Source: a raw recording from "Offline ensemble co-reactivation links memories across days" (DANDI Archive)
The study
The authors image neurons in dorsal CA1 of the mouse hippocampus, with EEG and EMG, as mice explore a neutral chamber, receive weak or strong foot shocks in another chamber two days later, rest in the home cage, and are tested in the shock, neutral and novel chambers. They ask whether reactivation of groups of neurons after learning links memories from different days.

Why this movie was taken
It is one recording of many, from a 5 min test in a novel chamber 2 days after weak (0.25 mA) shocks; no shocks here. Freely moving adult male wild-type mouse Ca_EEG3-4; head-mounted one-photon Miniscope through an implanted lens. Neurons express GCaMP6f, brighter when calcium rises with firing. Left: fluorescence, vessels dark. Right: dF/F against each pixel's 25th percentile in the clip, -2.7% (black) to +46.5% (white); brain movement can also outline vessels. 173 frames over 57.78 s, about 0.33 s apart, each averaging 10 raw frames, so fast events blur; pixels binned 2x2; no motion or bleaching correction. Scale not recorded. Scored freezing: 12.3-13.4, 14.4-15.0, 16.9-19.8, 22.3-23.1, 24.7-25.6, 26.4-27.2, 30.5-31.3, 34.5-36.3, 44.3-50.4, 52.2-53.0, 53.0-54.2 s.

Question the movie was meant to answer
Which CA1 neurons are active in a novel chamber, when, and does activity differ between movement and freezing?

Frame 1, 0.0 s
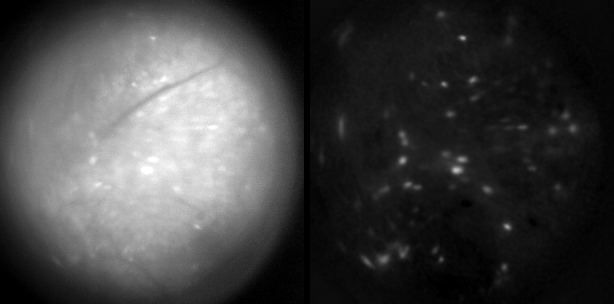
Dorsal CA1 is a densely packed sheet of mostly pyramidal neurons, seen here through a lens implanted above it, with a blood vessel crossing as a dark band because haemoglobin absorbs the light. When a neuron fires, calcium enters through voltage-gated channels and binds GCaMP6f; the indicator brightens quickly but dims more slowly, over hundreds of milliseconds to a few seconds, so each glow marks recent spiking, usually a burst. In other work, CA1 pyramidal cells fire sparsely, many of them at particular places, and inhibitory interneurons help keep the active set small. A new chamber should therefore recruit its own combination of cells, possibly overlapping with combinations from earlier experiences. The recording asks which cells join in, and whether the active set changes when the mouse stops and freezes.

The mouse is not scored as freezing now, and the network is already sparsely active: a few dozen compact, soma-sized spots stand above baseline in dF/F, including a bright neighbouring pair near the centre, while most of the tissue stays near baseline. Those cells probably fired shortly before or during this frame. A couple of dark, cell-sized spots sit slightly below their own baseline, so those cells are probably quiet now. Stretched shapes near the rim probably reflect lens aberration, not cell form.

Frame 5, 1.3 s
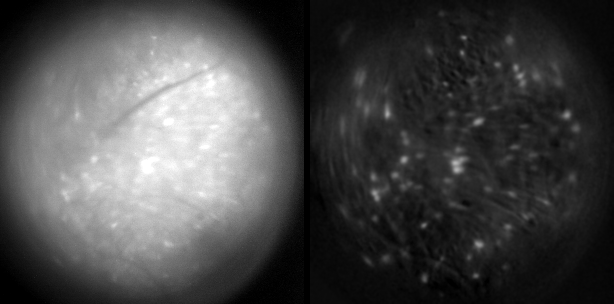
The active set is turning over within about a second while the mouse is not scored as freezing. A third neuron lights up beside the bright central pair, starting by 0.3 s and strong by 0.7 s, as does a cell just below the vessel. A small group near the vessel's far end follows, gaining its third member only by 1.3 s. Meanwhile the cells beside the vessel that glowed at the start, and a cluster near the lower rim, dim gradually, as expected when firing stops and calcium is cleared. The central pair stays bright, so those cells probably kept firing.

This staggered recruitment argues against one synchronous population burst. It would fit place-related cells handing over as the mouse moves, but position is not shown, so that is a guess.

The fine light-dark ripples that appear across the tissue probably come from brain movement, so the faintest new spots should not be counted as neurons.

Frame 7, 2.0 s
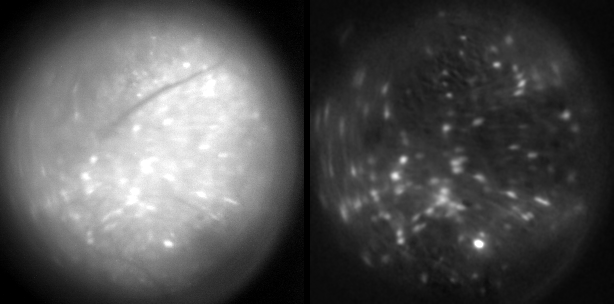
A larger group of CA1 neurons is now recruited nearly together, while some earlier active cells fade. A neuron toward the lower rim, already glowing faintly, jumps to near the top of the dF/F scale by 1.7 s and stays there, which suggests a strong burst. Below the central trio, a cluster appears by 1.7 s and is stronger at 2.0 s. A pair to its left, small cells nearer the lower rim and several on the opposite side rise on the same schedule. The trio dims by 2.0 s, so its firing has probably slowed.

The new spots also brighten in raw fluorescence while the vessel barely shifts, so brain movement is unlikely to explain them. The haze within the cluster is probably out-of-focus cells or neuropil.

Recruitment is therefore more coordinated than in the previous interval, though still partial. Shared input during exploration or a brief network burst could cause it; 0.33 s sampling cannot distinguish them. Freezing is not scored here.

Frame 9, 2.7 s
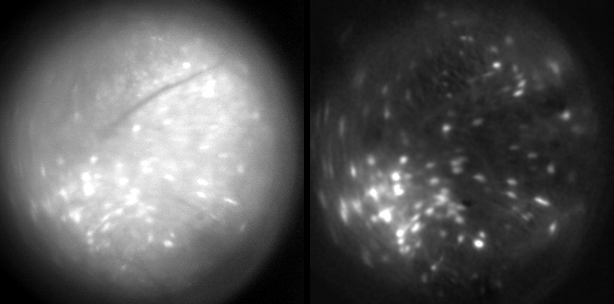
CA1 activity now surges in one neighbourhood rather than across the whole sheet. At 2.4 s the neurons around the pair left of the central cluster brighten only modestly. By 2.7 s many of them jump together, several to near the top of the dF/F scale, along with the haze between them. Such a steep shared rise suggests near-simultaneous bursts, with neuropil or out-of-focus cells adding the haze.

Elsewhere activity stays sparse: the central trio remains dim, the strong neuron near the lower rim begins to fade, and only scattered cells rise on the opposite side.

In other work, neighbouring CA1 place cells usually do not share place fields, so place coding alone explains such a compact patch poorly. Shared excitatory input or brief local release from inhibition is possible. A slight focus shift may sharpen some cells, but would not easily brighten both somata and haze. Freezing is not scored, so this surge is not tied to it.

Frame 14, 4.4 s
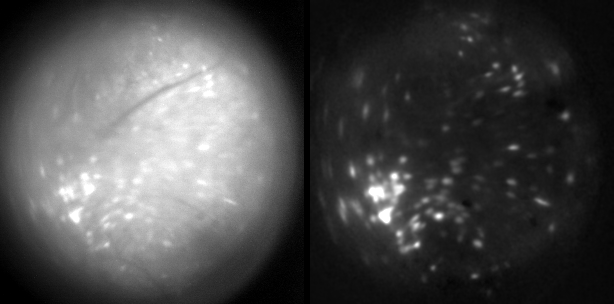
The surge contracts to a persistent core while the neurons around it fall quiet. By 3.0 s the patch has gained more cells, including two at its lower edge, and several core somata stay at the top of the dF/F scale through 4.4 s, although the area that bright roughly halves between 4.0 and 4.4 s. Because the scale clips these cells, a slow fall from a very high peak could look like continued firing, so sustained spiking is possible but not shown. Recruitment itself took about a second: some cells jumped together, others climbed more gradually. The surrounding haze and the central cluster fade from about 3.0 s, although one neuron in the arc of cells beside the core brightens at 3.4-3.7 s and stays bright. The centre of the active patch moves steadily outward toward the rim.

Near the vessel's far end, a separate small group joins gradually, so recruitment elsewhere remains sparse and staggered.

Local excitation or a short release from inhibition followed by slow calcium clearance could both produce this. Slow calcium waves, reported in CA1 after strong viral indicator expression [PMC11265795], are another possibility: the outward shift fits one, but most cells rose within about a second, without a sharp advancing edge. Freezing is still not scored.

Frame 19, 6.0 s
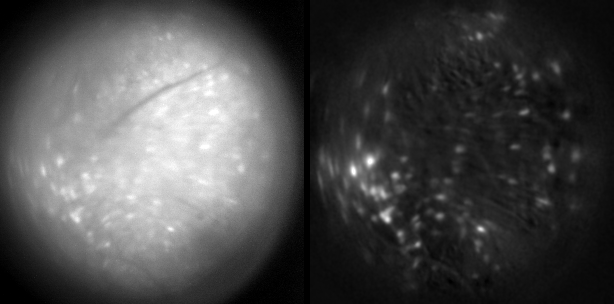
The core of the local surge is now winding down, while firing passes to neurons at its edge and elsewhere in CA1. The core cells dim steadily to well below their peak by 6.0 s, and the ones that leave the top of the scale then lose about half their glow in 1-2 s, as isolated cells in this animal commonly do. That is compatible with firing that has simply stopped, followed by slow calcium clearance, so tapering spikes need not be invoked. The arc beside the core and the group near the vessel's far end also fade.

Just outside the core, one neuron that had been dimming brightens again from about 5.0 s and is strong by 5.7 s, beside an elongated neighbour that stays bright. Cells nearer that rim follow, so the centre of activity keeps moving outward. This outward shift keeps a slow calcium wave possible, but cells near the opposite rim also rise from about 5.4 s and another below the centre by 5.7-6.0 s, so a single spreading front does not explain everything. Separate recruitment by changing inputs is equally plausible.

Brain movement ripples the tissue by 5.7-6.0 s, making faint rim changes uncertain. Freezing is still not scored, so the handover occurs without a scored freezing bout.

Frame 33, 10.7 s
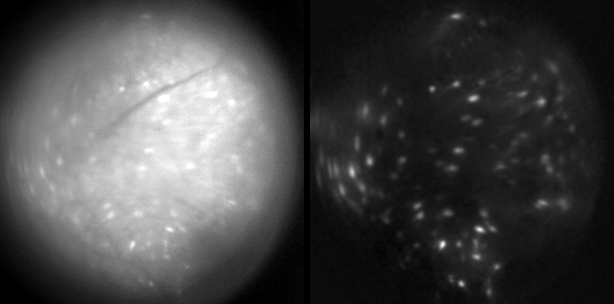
CA1 moves away from one dominant neighbourhood to a scattered set of active neurons. The earlier core keeps dimming, and most of its cells are near baseline by 10.7 s. A neuron below the centre, already rising at 6.0 s, gains active neighbours and haze by 6.7 s. The haze soon clears, but this neuron and a close partner stay bright through 10.1 s, far longer than one GCaMP6f transient, so they probably fire repeatedly.

Other neurons join singly: one above the vessel by 6.7 s, one near the centre by 7.7 s, and one just below the vessel by 8.4 s. As the small cluster fades, another cell beside it appears at 10.1 s and is strong by 10.7 s.

These separate sites have no visible front linking them, which weakens the slow-wave idea. Changing inputs to different cells, perhaps place-related, fit better, though local coactivity persists. The ripples clear by 7.7 s, so these compact cells are credible. All of this precedes the first scored freezing bout, so turnover does not require freezing.

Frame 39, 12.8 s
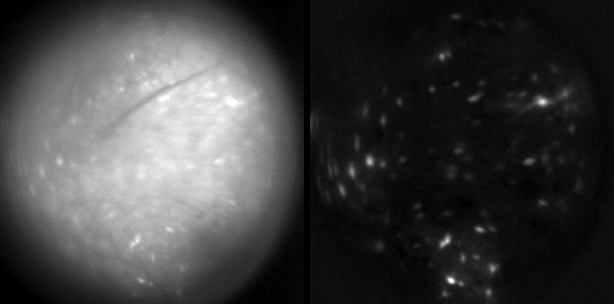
CA1 activity narrows as the mouse comes to a stop: many scattered cells and the diffuse background dim between about 11.4 and 12.8 s, while a few neurons fire strongly. Near the lower rim, a cell lights up against an already bright neuron from 11.4 s, and another nearby jumps to near the top of the dF/F scale by 11.8 s. Haze around them peaks at about 12.1-12.4 s, suggesting brief local coactivity. A neuron opposite the former core rises over 11.4-12.1 s.

Scored freezing begins at 12.3 s, so these recruitments and the start of the decline precede it. A neuron below the vessel's far end, already glowing, behaves differently: it starts to climb at about 12.1 s, but most of its rise falls after freezing onset and it is still gaining at 12.8 s. Streaks beside it may be active processes, or aberration. A small group above the vessel also emerges during freezing, at 12.4 s.

Averaged over the sheet, dF/F falls from about 4% to under 1% in this second and a half. The dimming probably reflects reduced drive as movement slows, though a small focus shift could contribute. One bout cannot establish freezing-related cells.

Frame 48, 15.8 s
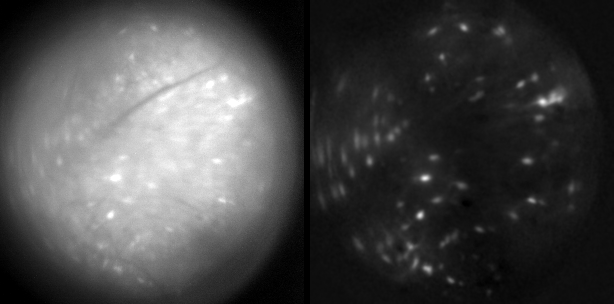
CA1 stays quiet through two short freezes, then replaces much of its active set as the mouse starts moving again. Across the sheet, dF/F bottoms out at about 13.1 s inside the first bout, edges up only slightly after it ends at 13.4 s, and falls back in the second bout (14.4-15.0 s). The broad recovery comes after that: the average climbs from near zero at 14.8 s to about 3.4% by 15.5 s. This strengthens the link between dimming and stopping, although slow calcium clearance blurs the timing and two bouts are few.

Recruitment of single cells does not wait for movement. A neuron below and beside the centre, faint at 14.1 s, fires strongly by 14.8 s, within the second bout, and cells above the vessel and near its far end rise in the same interval. By 15.5 s another strong neuron and groups along the rim beyond the vessel's near end and the adjoining lower rim have joined, and several brighten further by 15.8 s. Renewed movement may bring this larger wave fresh input.

The neuron below the vessel's far end stays bright throughout, so its activity is not specific to freezing. Brain-movement ripples at 14.8 s make only the faintest new spots doubtful.

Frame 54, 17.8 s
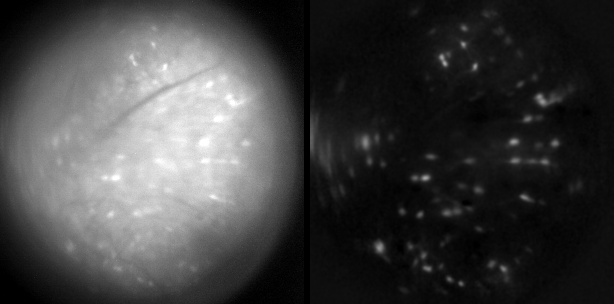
CA1 keeps replacing its active cells as the mouse goes from movement into the longer freezing bout that begins at 16.9 s, but total activity falls once it stops. Before the bout, a neuron lights up against the strong cell below the centre at 16.1 s, and others join near both sides of the lower rim and above the vessel by 16.5 s. The average dF/F across the sheet holds near 3% until 17.1 s, then drops below 1% by 17.8 s, as the strong central pair, the lower-rim cells and many cells beyond the vessel's near end fade.

Against that decline, a row of neurons between the centre and the rim below the vessel's far end is just detectable at 16.8 s and clear by 17.1-17.5 s. Because each frame averages about 0.33 s, its start cannot be placed before or after freezing onset. More cells appear above the vessel and below the centre by 17.8 s.

On the lower rim, one neuron dims as its neighbour brightens, a local handover. With the animal scored as still, changing position is an unlikely driver of the newest recruitment; internally generated activity or changed sensory and arousal input is possible. Stopping therefore goes with less overall activity here without silencing recruitment.

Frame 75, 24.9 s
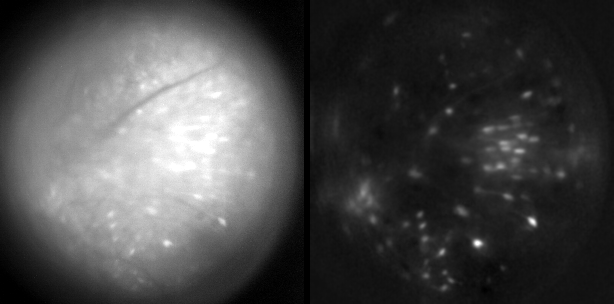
CA1 recruits a compact group in mid-freeze while the rest of the sheet falls quiet, then starts a surge in a different neighbourhood just before the next freeze. Neighbouring neurons below the centre brighten together with haze from 18.1 to 18.8 s, well inside the 16.9-19.8 s bout, so stillness does not prevent local coactivity. The sheet as a whole keeps dimming and is quietest near 19.5 s, still within the bout; it recovers partly only after freezing ends.

During movement, the neuron below the centre that fired at 14.8 s fires strongly again by 21.5 s, along with a lower-rim group, then dims through the 22.3-23.1 s bout. A cell beside the vessel rises during that bout and peaks at 23.2 s. Another, between the centre and the lower rim on the far-end side, climbs steadily from about 22 s.

Neurons between the centre and the rim below the vessel's far end begin to glow with haze at 24.2-24.5 s, before freezing at 24.7 s, and by 24.9 s many are bright, also in raw fluorescence. A second strong neuron near the lower rim and a patch beyond the vessel's near end join at 24.9 s. Freezing therefore did not trigger the surge, though it grows after onset.

Sharp-wave ripples synchronise CA1 cells during immobility in other work and could contribute, but no EEG is shown.

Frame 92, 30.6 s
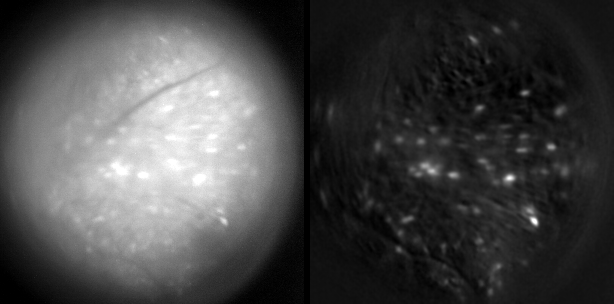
CA1 reaches its broadest activity since the first seconds during a freezing bout, shifts to the centre in the next bout, then quiets and recruits a new compact cluster. From 24.9 to 25.5 s, before the bout ends at 25.6 s, the earlier patch and a tight group near the rim beyond the vessel's near end climb together with haze, and many scattered cells join. Two distant neighbourhoods rising within about a third of a second fit shared input better than one spreading wave. Both then decline.

A second, smaller rise centres on neurons near the middle of the field at 26.9-27.2 s, inside the 26.4-27.2 s bout. One central neuron, visible from 25.5 s, becomes strong then and stays bright, suggesting continued firing. A neuron nearer the lower rim, on the far-end side, also stays bright throughout.

Activity declines from 27.5 to 29.6 s without scored freezing, so quieting does not require immobility. A cluster of neighbours beside the central cell starts to glow at 29.9-30.2 s, shortly before freezing at 30.5 s, and is bright by 30.6 s. Tissue displacement outlines vessels by then and makes faint changes unreliable, but not these compact somata.

Surges therefore begin both within freezing and outside it, as shifting shared input or local excitability would allow.

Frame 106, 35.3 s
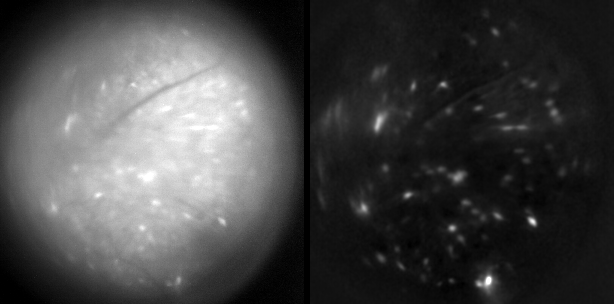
CA1 produces another local surge, this time during immobility, then passes activity between neighbours before recruiting new cells in the next freeze. Two separate groups at the lower rim, at most faint at 30.6 s, jump together at 30.9-31.2 s, inside the 30.5-31.3 s bout, and glow with surrounding haze until about 31.6 s. Tissue displacement persists at first, but would not easily create both haze and lasting somata. The haze thins by 32.2 s while several cells outlast it.

The cluster beside the central cell peaks at 31.2 s and fades. As it fades, adjacent neurons nearer the centre brighten from about 33.6 s to a peak near 34.6 s. This handover starts before freezing at 34.5 s. As that bout begins, a lower-rim neuron flares to near the top of the dF/F scale between 34.3 and 34.9 s, and by 35.3 s cells above the vessel and below the centre have joined and an elongated cell beyond the vessel's near end has strengthened.

Freezing therefore permits both local surges and scattered recruitment, probably through internally generated input. One neuron toward the lower rim, on the far-end side, has glowed since about 22 s across both states and begins to decline only now, suggesting sustained firing or abnormally high calcium.

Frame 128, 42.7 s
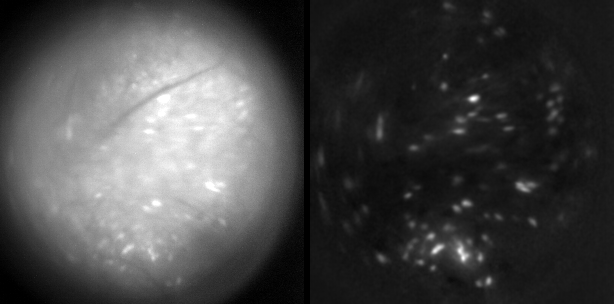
CA1 activity now builds toward its lower rim outside scored freezing, passing through adjoining groups of neurons. As the freezing bout ends at 36.3 s, this region is quiet apart from one strong neuron at the edge that is already dimming. A neighbouring pair fires strongly by 37.6 s and peaks near 38.3 s, the edge neuron fires again, a compact group beside the pair peaks at 39.0-39.3 s, and many small cells farther along glow together through haze by 39.6 s. That haze thins by 41.3 s while several somata persist, then an adjacent neighbourhood back toward the first pair surges abruptly at 41.7-42.0 s and holds to 42.7 s, with cells near the top of the dF/F scale that are also bright in raw fluorescence.

The handover takes seconds and doubles back, so one advancing front does not explain it. Still, a slow calcium wave regains plausibility over my earlier doubts, because neighbours are repeatedly recruited in turn; shifting shared input could do the same.

Separate neurons just below the vessel also join by 42.7 s, one strongly. Freezing is not scored after 36.3 s, so such surges clearly do not need immobility.

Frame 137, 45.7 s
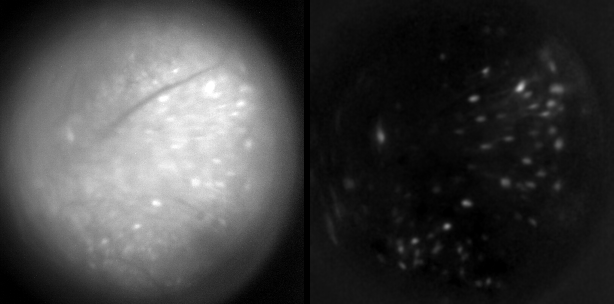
CA1's dominant activity now shifts from the lower rim to the neighbourhood below the vessel's far end, and the sheet as a whole dims as the mouse settles into its longest freezing bout. The lower-rim surge holds until 43.0 s and fades by 43.7 s, when an adjoining group is already gaining faint haze. By 44.3 s that group glows together and a strong neuron lights up beside it. Freezing starts at 44.3 s, so this handover began before it, as did the overall decline, which then continues to near baseline by 45.7 s. The haze clears, while several cells dim more slowly.

Between 45.0 and 45.7 s, well inside the bout, a modest group of neurons beneath the vessel's far end and along its rim brightens, one strongly and also in raw fluorescence. A few rim cells there were already active, so the group expands rather than starting from silence, and it is far weaker than the lower-rim surge. The quiet tissue between the two sites shows no front crossing it, so a wave may explain the local handover but not this shift; internally generated input is possible.

One neuron below the centre glows throughout, so its activity does not distinguish movement from freezing.

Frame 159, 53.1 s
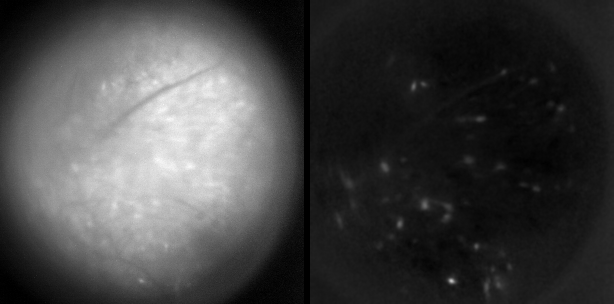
CA1 makes a small second burst and then falls into its deepest lull within the longest freezing bout (44.3-50.4 s). Most cells beneath the vessel's far end dim by 47.0 s as a few lower-rim neurons fire strongly. By 48.0 s a neuron below the vessel glows with its neighbour and surrounding haze, also in raw fluorescence, while cells beyond the vessel and along the lower rim join. Average activity reaches the clip's minimum near 49.4 s, still in freezing, and recovers only slightly by 51.4 s once the bout has ended.

During the lull, a few neurons below that pair brighten one after another: the next cell down peaks at 50.1 s and one beyond it at about 51.7-52.1 s. The pair itself does not hand over; one member fades while the other stays steady. Three cells are too few to call a sequence, and a small focus drift could mimic it.

The long-glowing neuron below the centre fades smoothly, halving in about 3 s, and is near baseline by 51.7 s, which argues against permanently high calcium. A lower-rim neuron fires from 51.7 s, just before freezing resumes at 52.2 s, whereas a pair above the vessel and a small group below the centre follow at 52.4-53.1 s, after its onset.

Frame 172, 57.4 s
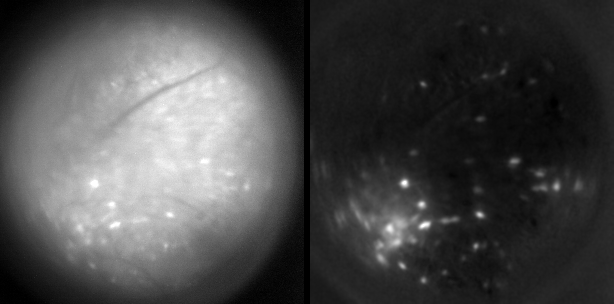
CA1 ends with one of its strongest local surges, about three seconds after the last scored freezing bout ends at 54.2 s. Activity first passes between small groups: a lower-rim neuron fires strongly by 53.7 s, within that bout, and its neighbours join in a row through 55.1 s. As the row fades, a group near the rim below the vessel's far end builds from 55.1 to 56.8 s.

A few neurons at the rim beyond the vessel's near end are already active at 56.1 s, and nearby cells fire strongly by 56.8 s. Only then, by 57.4 s, do many neighbours and the haze between them brighten together, also in raw fluorescence. This suggests gradual local recruitment followed by near-synchronous firing, perhaps through shared input or reduced inhibition. A local calcium wave remains possible, but no front links this site to the opposite rim group.

Over this clip, different CA1 subsets take turns in both states. Without EEG or position, one recording cannot identify freezing-specific cells.

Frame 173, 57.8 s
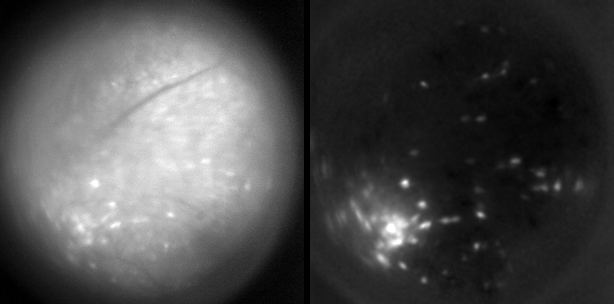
CA1's final surge is still building when the clip ends, and it intensifies in place. Between 57.4 and 57.8 s, the core neuron and a neighbour toward the lower rim reach the top of the dF/F scale, and the haze joining them thickens. Both also brighten in raw fluorescence, with little vessel shift, so continued firing with neuropil or out-of-focus cells is likely. This rise spans at least two frames, so my "near-synchronous" was too strong: some cells keep climbing.

Several neurons on the central side of the core that fired strongly earlier hold or dim slightly, so they are not all driven together. The surge stays centred on the same cells with no clear travelling front, which favours sustained local excitation or reduced inhibition, though a slow wave cannot be excluded before its decay is seen.

Elsewhere activity stays sparse, apart from a faint neuron joining its neighbour between vessel and centre. No freezing has been scored since 54.2 s, so this surge does not require immobility.

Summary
CA1 pyramidal neurons fire sparsely under inhibitory control. Each burst admits calcium that brightens GCaMP6f, so a glow marks recent spiking; in this mouse isolated cells typically took about 1.6 s to lose half their glow, so it can outlast firing by seconds. A few dozen neurons were usually active at a time, and the set kept changing. On that background, neighbouring cells and the haze between them repeatedly surged together. The first and largest surge (2.7-4.4 s) lay near the rim beyond the vessel's near end, during the clip's most vigorous stretch of movement. Scattered firing followed (6.7-12 s). The next broad peak, at 25.5 s, joined two distant neighbourhoods that rose almost together. Later surges came at the lower rim (31.2 and 42.0-43.0 s), and the last, at 57.4-57.8 s, returned close to the first site and was still building as the clip ended. Quiet periods came near 13.1, 19.5 and 49.4 s, all within freezing, with a partial dip near 29.6 s. A few neurons held their glow for many seconds, which suggests repeated firing or slow calcium clearance. Shared excitation, reduced inhibition or slow calcium waves could produce the surges; the movie does not separate them.

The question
Partly. The movie shows where and when CA1 neurons are active: scattered cells at 0.0 s, the local surge at 4.4 s, and a different set at 17.8 s, in freezing. Overall activity tends to be lower in freezing: average dF/F across the sheet was 0.9% against 2.8% outside it (0.9% against 1.9% after 12 s), and it rose with the mouse's body movement. The evidence is modest: bouts are few and short, calcium clears slowly, much of the contrast comes from the opening seconds and the long 44.3-50.4 s bout, and brain movement or focus may contribute. Clips of this mouse from the shock chamber lean the same way, but within what chance could give. Freezing does not silence CA1: surges occur outside it (2.7-4.4, 42.0, 57.8 s) and within it (25.5, 31.2 s), and the surge that peaks at 25.5 s had begun just before the mouse froze. Some neurons stay active across both states. Freezing-selective cells would need cell-by-cell traces over the full test. Local surges also occur in this mouse's home cage, before and after shocks, so they are not a signature of novelty or fear; novelty-specific cells would need matched neurons across chambers.

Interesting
1. Compact neighbourhoods surge with haze, and the first and last surges occupy nearby tissue (4.4, 57.8 s). During the first, the centre of activity moved outward by about a quarter of the lens width in under 4 s. This could reflect locally shared input, weakened inhibition or abnormal calcium waves like those reported after viral indicator expression [PMC11265795], though most cells here rose within about a second rather than along a slow front. I am confident of the surges, unsure of their cause. Test with faster unaveraged frames, the simultaneous EEG, and lower GCaMP expression.

2. Two neurons glowed for many seconds across movement and freezing: one toward the lower rim from about 22 to 46 s, one below the centre from about 35 to 50 s, both fading smoothly. They may fire persistently, be interneurons, or clear calcium poorly. Glows in this mouse decay more than twice as slowly as in another mouse of the study (0.66 s to halve), so indicator level or calcium handling may contribute. The long glows are fairly sure, the identities are not. Test with motion-corrected traces, cell-type labelling and repeated sessions.

3. The same neuron below the centre fired strongly at about 14.8 s, during a freeze, and again at 21.5 s, outside one. It could be a place-related cell revisited, part of a recurring ensemble, or chance. The repeat is sure, its meaning is not. Test with position tracking and with whether the same partners fire each time.

